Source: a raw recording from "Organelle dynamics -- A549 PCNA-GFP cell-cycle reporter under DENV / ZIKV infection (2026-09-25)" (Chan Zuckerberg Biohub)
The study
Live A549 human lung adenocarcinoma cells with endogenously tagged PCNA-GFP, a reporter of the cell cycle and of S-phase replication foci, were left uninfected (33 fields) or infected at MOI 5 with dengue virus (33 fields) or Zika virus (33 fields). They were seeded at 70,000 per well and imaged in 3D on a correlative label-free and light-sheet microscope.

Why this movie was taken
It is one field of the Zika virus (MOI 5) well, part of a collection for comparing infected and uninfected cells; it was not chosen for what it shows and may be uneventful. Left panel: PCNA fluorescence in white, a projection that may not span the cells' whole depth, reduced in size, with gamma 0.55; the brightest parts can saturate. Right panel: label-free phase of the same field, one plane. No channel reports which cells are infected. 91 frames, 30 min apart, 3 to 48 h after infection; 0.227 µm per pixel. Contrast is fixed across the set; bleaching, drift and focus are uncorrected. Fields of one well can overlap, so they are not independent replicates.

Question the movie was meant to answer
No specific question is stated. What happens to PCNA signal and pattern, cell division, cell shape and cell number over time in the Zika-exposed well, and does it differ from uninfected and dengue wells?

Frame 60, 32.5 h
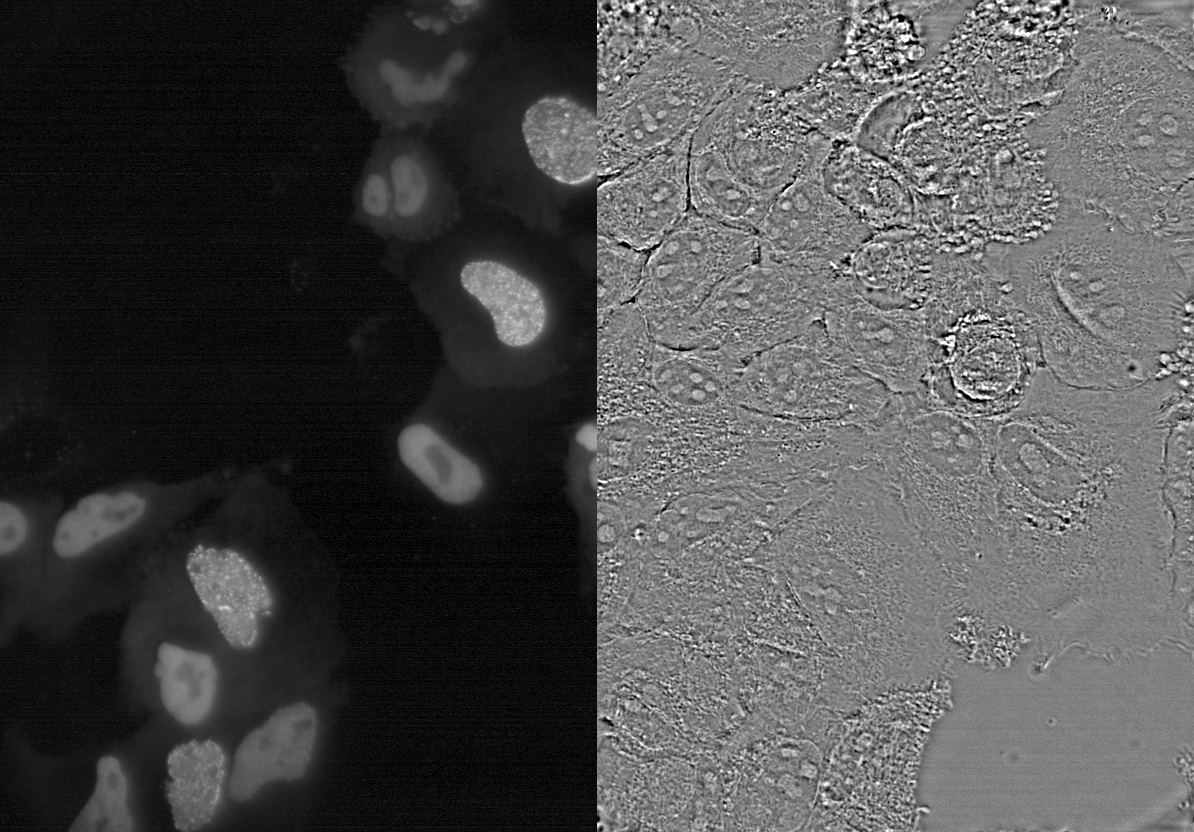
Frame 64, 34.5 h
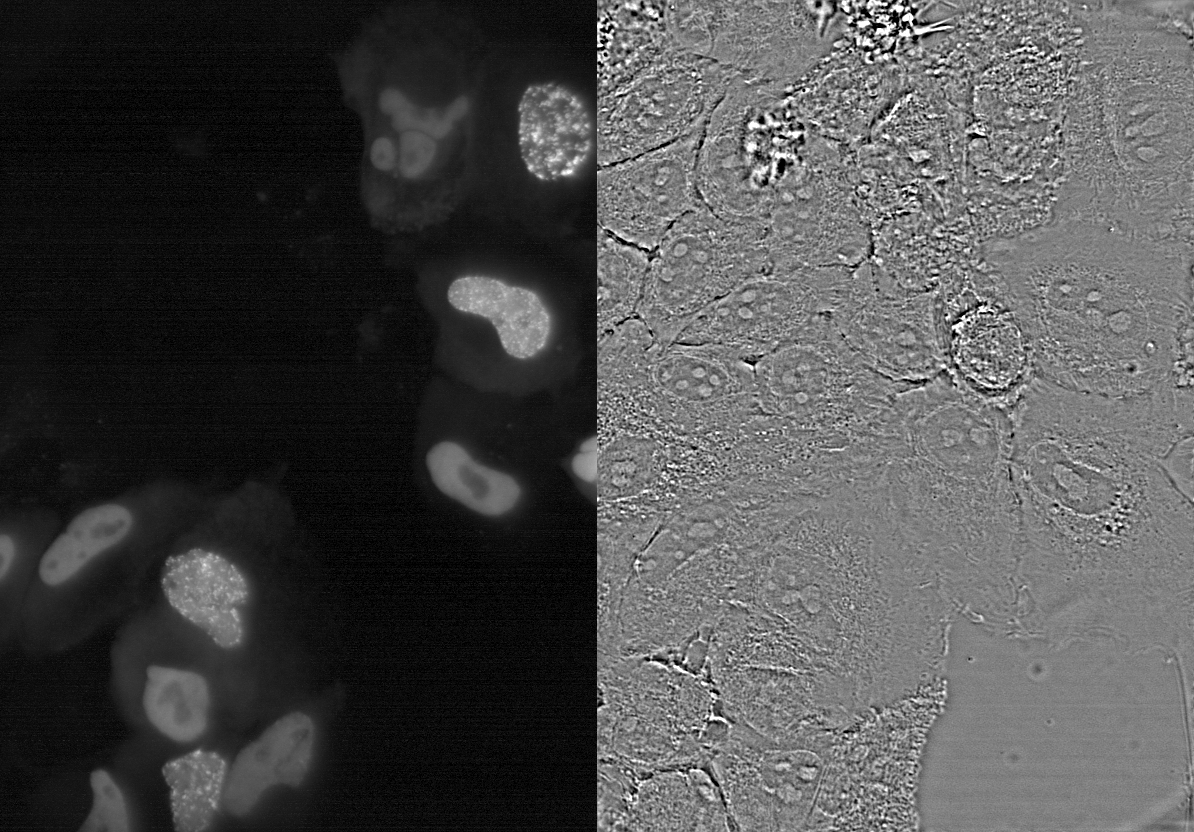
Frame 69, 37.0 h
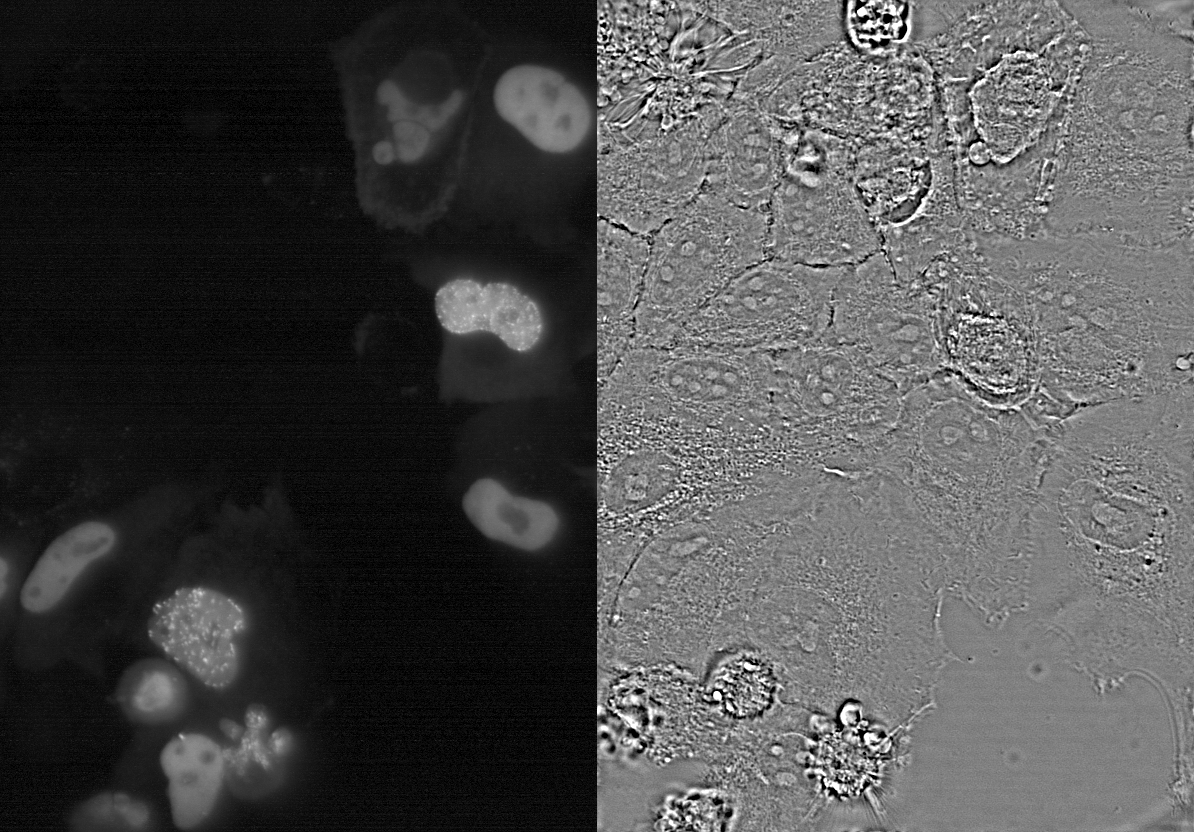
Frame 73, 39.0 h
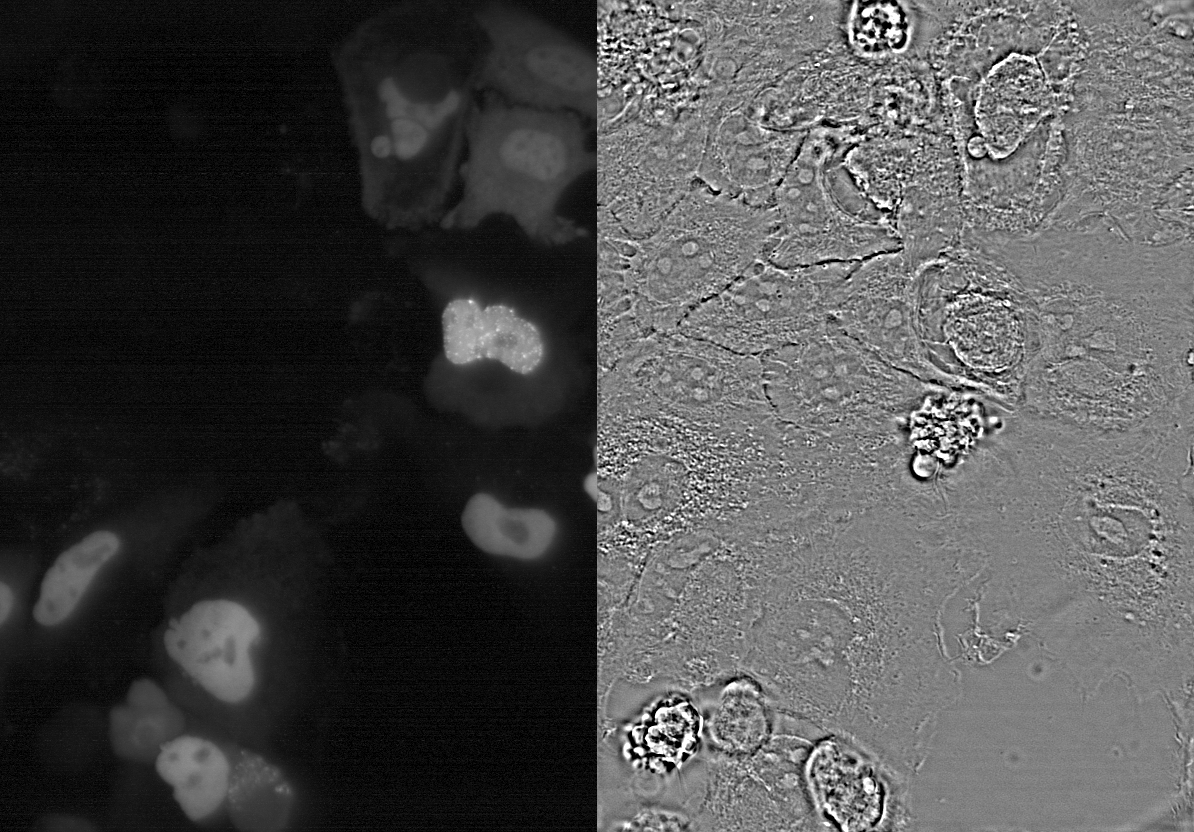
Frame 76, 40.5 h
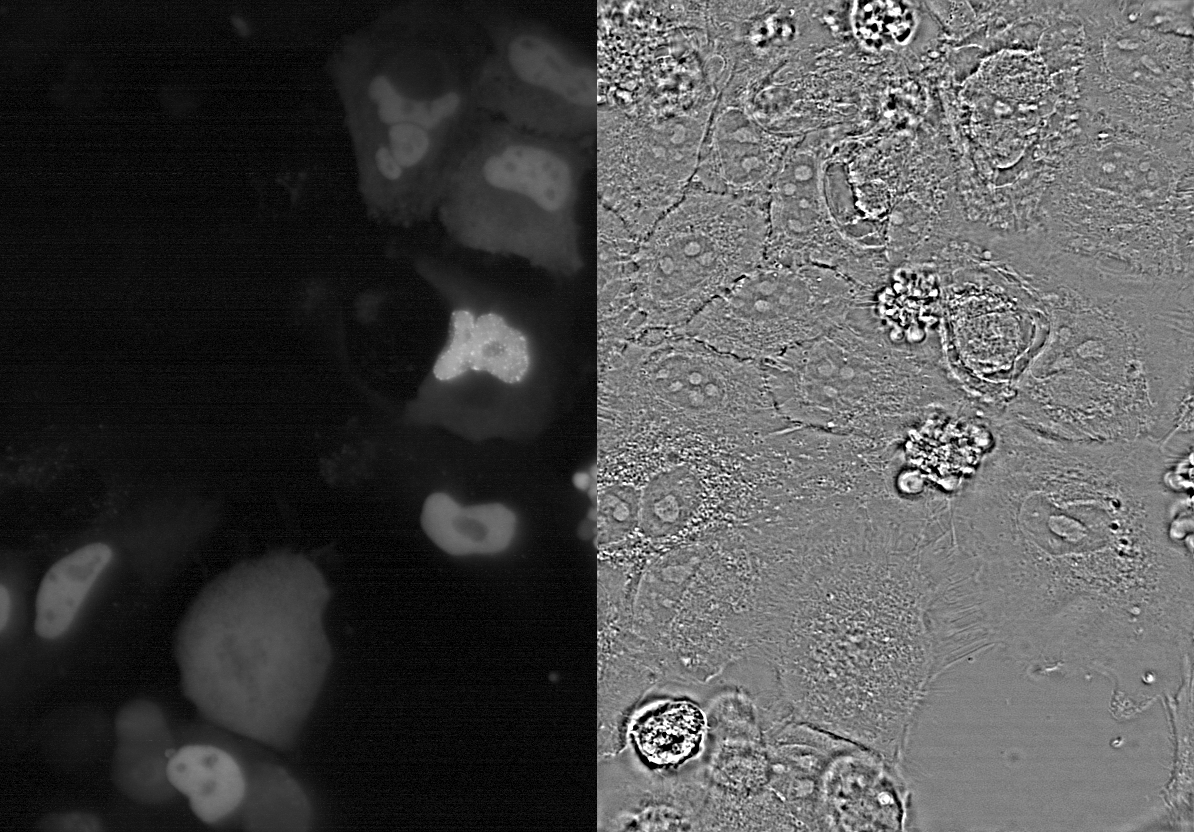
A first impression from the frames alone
Tagged nuclei bend into kidney or crescent shapes around a PCNA-poor juxtanuclear zone. Seen: the kidney nucleus turns from rounded (24.5 h) to deeply indented and lobed (35-48 h), and a dark oval zone lies in PCNA-containing cytoplasm within its bay, clearest at 39-47 h. An upper right daughter's nucleus is nearly oval at 40 h and curves over 41.5-48 h around a similar dimmer zone. The elongated cell becomes bean-shaped from about 33 h. Inference: a compact organelle mass, such as reorganised ER, Golgi-centrosome region, vacuole or viral factory, could exclude PCNA and press on the nucleus. Zika replication compartments are known to be perinuclear. A thin or overlapped region of the cell, or normal centrosomal indentation, would also fit. This extends the untagged granular-zone observation to cells whose cycle history is known.

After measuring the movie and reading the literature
Nuclei curve around a dim zone after Zika
In two fields of one Zika-exposed well, a few cell nuclei slowly turned from ovals into kidneys or crescents, most of them around a patch of cytoplasm that looks poor in the tagged protein, but whether the virus, a compact organelle mass or thin cytoplasm causes this was not tested.

The tests that would name the cause could not be run: there is no stain for virus, ER, Golgi or centrosome, and no z-stack. One test that was run came out against the claim: no measure of dimness separated infected from uninfected wells. What follows is a shape result plus a patch judged by eye.

Three of the three cells named by the first reader bend. The kidney cell's solidity falls from 0.97 at 19 h to 0.86 at 46 h, the daughter's from about 0.97 to 0.84 in 8 h, the elongated cell's from 0.98 to 0.92. A smooth dim patch lies in the bay in two of these three and turns with the nucleus. A fourth cell, a daughter of the 18 h division, curls around a round dim patch from about 20 h. So bay and patch go together in 3 of 4 bending cells, all chosen because they bend.

Beyond this movie, one horseshoe nucleus around a dim zone appears in one of two other Zika fields; the second has too few live tagged cells. One dengue cell shows a dim oval, but its nucleus measures 0.96 when masked alone, so it does not count as a crescent. None of six tracked uninfected nuclei in two fields formed a bay around a zone, though only three were followed to the end. The controls are not clean: one of the six has a weak dim zone beside a rounded nucleus, and crowded clusters have lobed nuclei. Whole-field scores pointed both ways: rising in two Zika fields, falling in dengue, and 0.23 at the end in one uninfected field.

A compact organelle mass beside the nucleus remains the likeliest reading, at about 45%. Zika and its relatives gather ER into perinuclear compartments that converge around and after 20 h, and the earliest case here fits that. A stress-enlarged centrosome-Golgi region, misshapen nuclei after division, and thin or overlapping cytoplasm remain open. The projection could not create the bending by bleaching or drift, though nuclear tilt could add to it; it could create the dim patch.

The nearest paper opened, PMC10754076, already has the compartment. The passages read there do not report nuclear bending; that time course is all that could be new, and it stands on four selected cells of one well. Blind scoring of all 99 fields with the archive's z-stacks would decide whether it is real, and staining whether it is viral.

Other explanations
1. Normal or stress-enlarged centrosome-Golgi-ER region with nuclear indentation, not specifically viral: about 30%. For: a weak dim zone in 1 of 6 control nuclei; heat stress gives kidney-shaped nuclei with organelle clustering (abstract). Against: that control nucleus stayed at 0.98. Needs organelle stains and a stressed uninfected control; not available. 
2. Nuclear misshaping after division or through aneuploidy, zone incidental: about 15%. For: uninfected clusters have lobed nuclei; several cases follow division. Against: the daughter indents hours after starting near-oval; kidney and elongated cells deform in interphase. Needs matched counts; not done. 
3. Thin cytoplasm, vacuole or untagged neighbour in a projection: about 10%. For: vacuoles in field 0113; no z-stack; dimness measures fooled by thin edges. Against: smooth single patch turning with the nucleus; granular phase.

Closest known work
Nearest opened: PMC10754076 (word-matched passages): live superresolution imaging; flavivirus ER clusters converge into perinuclear main replication compartments. Same: place and timing. Differs: ER and NS markers; the passages found do not report nuclear bending or PCNA exclusion. What would be left as new is only the live time course of nuclear bending next to a PCNA-poor patch, without proof that the patch is that compartment. 
PMC13517270 (opened, passages): Zika MR766 compartment is a juxtanuclear toroid around the centrosome; strain-dependent. Differs: fixed cells, no nuclear shape in passages found. 
PMC8699624 (opened, word search only, no match for shape or indentation terms). 
PMC5915449 (opened, passages): perinuclear Zika factories in Vero cells, lacking with dengue; nuclear fragmentation, no indentation in passages found. 
PMC12968617 (opened, passages): vimentin condenses near the nucleus in dengue-infected cells. 
PMC13325906 (abstract only): kidney-shaped nuclei under heat stress with organelle clustering, without virus. 
The figures of these papers were not seen and may show bent nuclei.

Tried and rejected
Automatic whole-field solidity: fraction below 0.9 rose in main (0.10 to 0.50) and field 0113 (0.07 to 0.46), but fell in dengue (0.12 to 0), was 0 at the end in field 0232, and held 0.09-0.28 in uninfected 0347 and 0-0.20 in uninfected 0092; touching nuclei and bright cytoplasm were mis-segmented, so it supports neither side. Enclosed-hole detector: mostly gaps between cells, controls included. Sector and ray dimness: did not separate conditions and did not rise with time in the kidney cell. Seeded tracks in a check: wrong seed for the kidney cell, merged masks for the uninfected mid and upper-right cells and for the dengue pair. A check returned nothing. Not done: blind scoring, z-stacks, remaining fields, onset order of zone and bay.

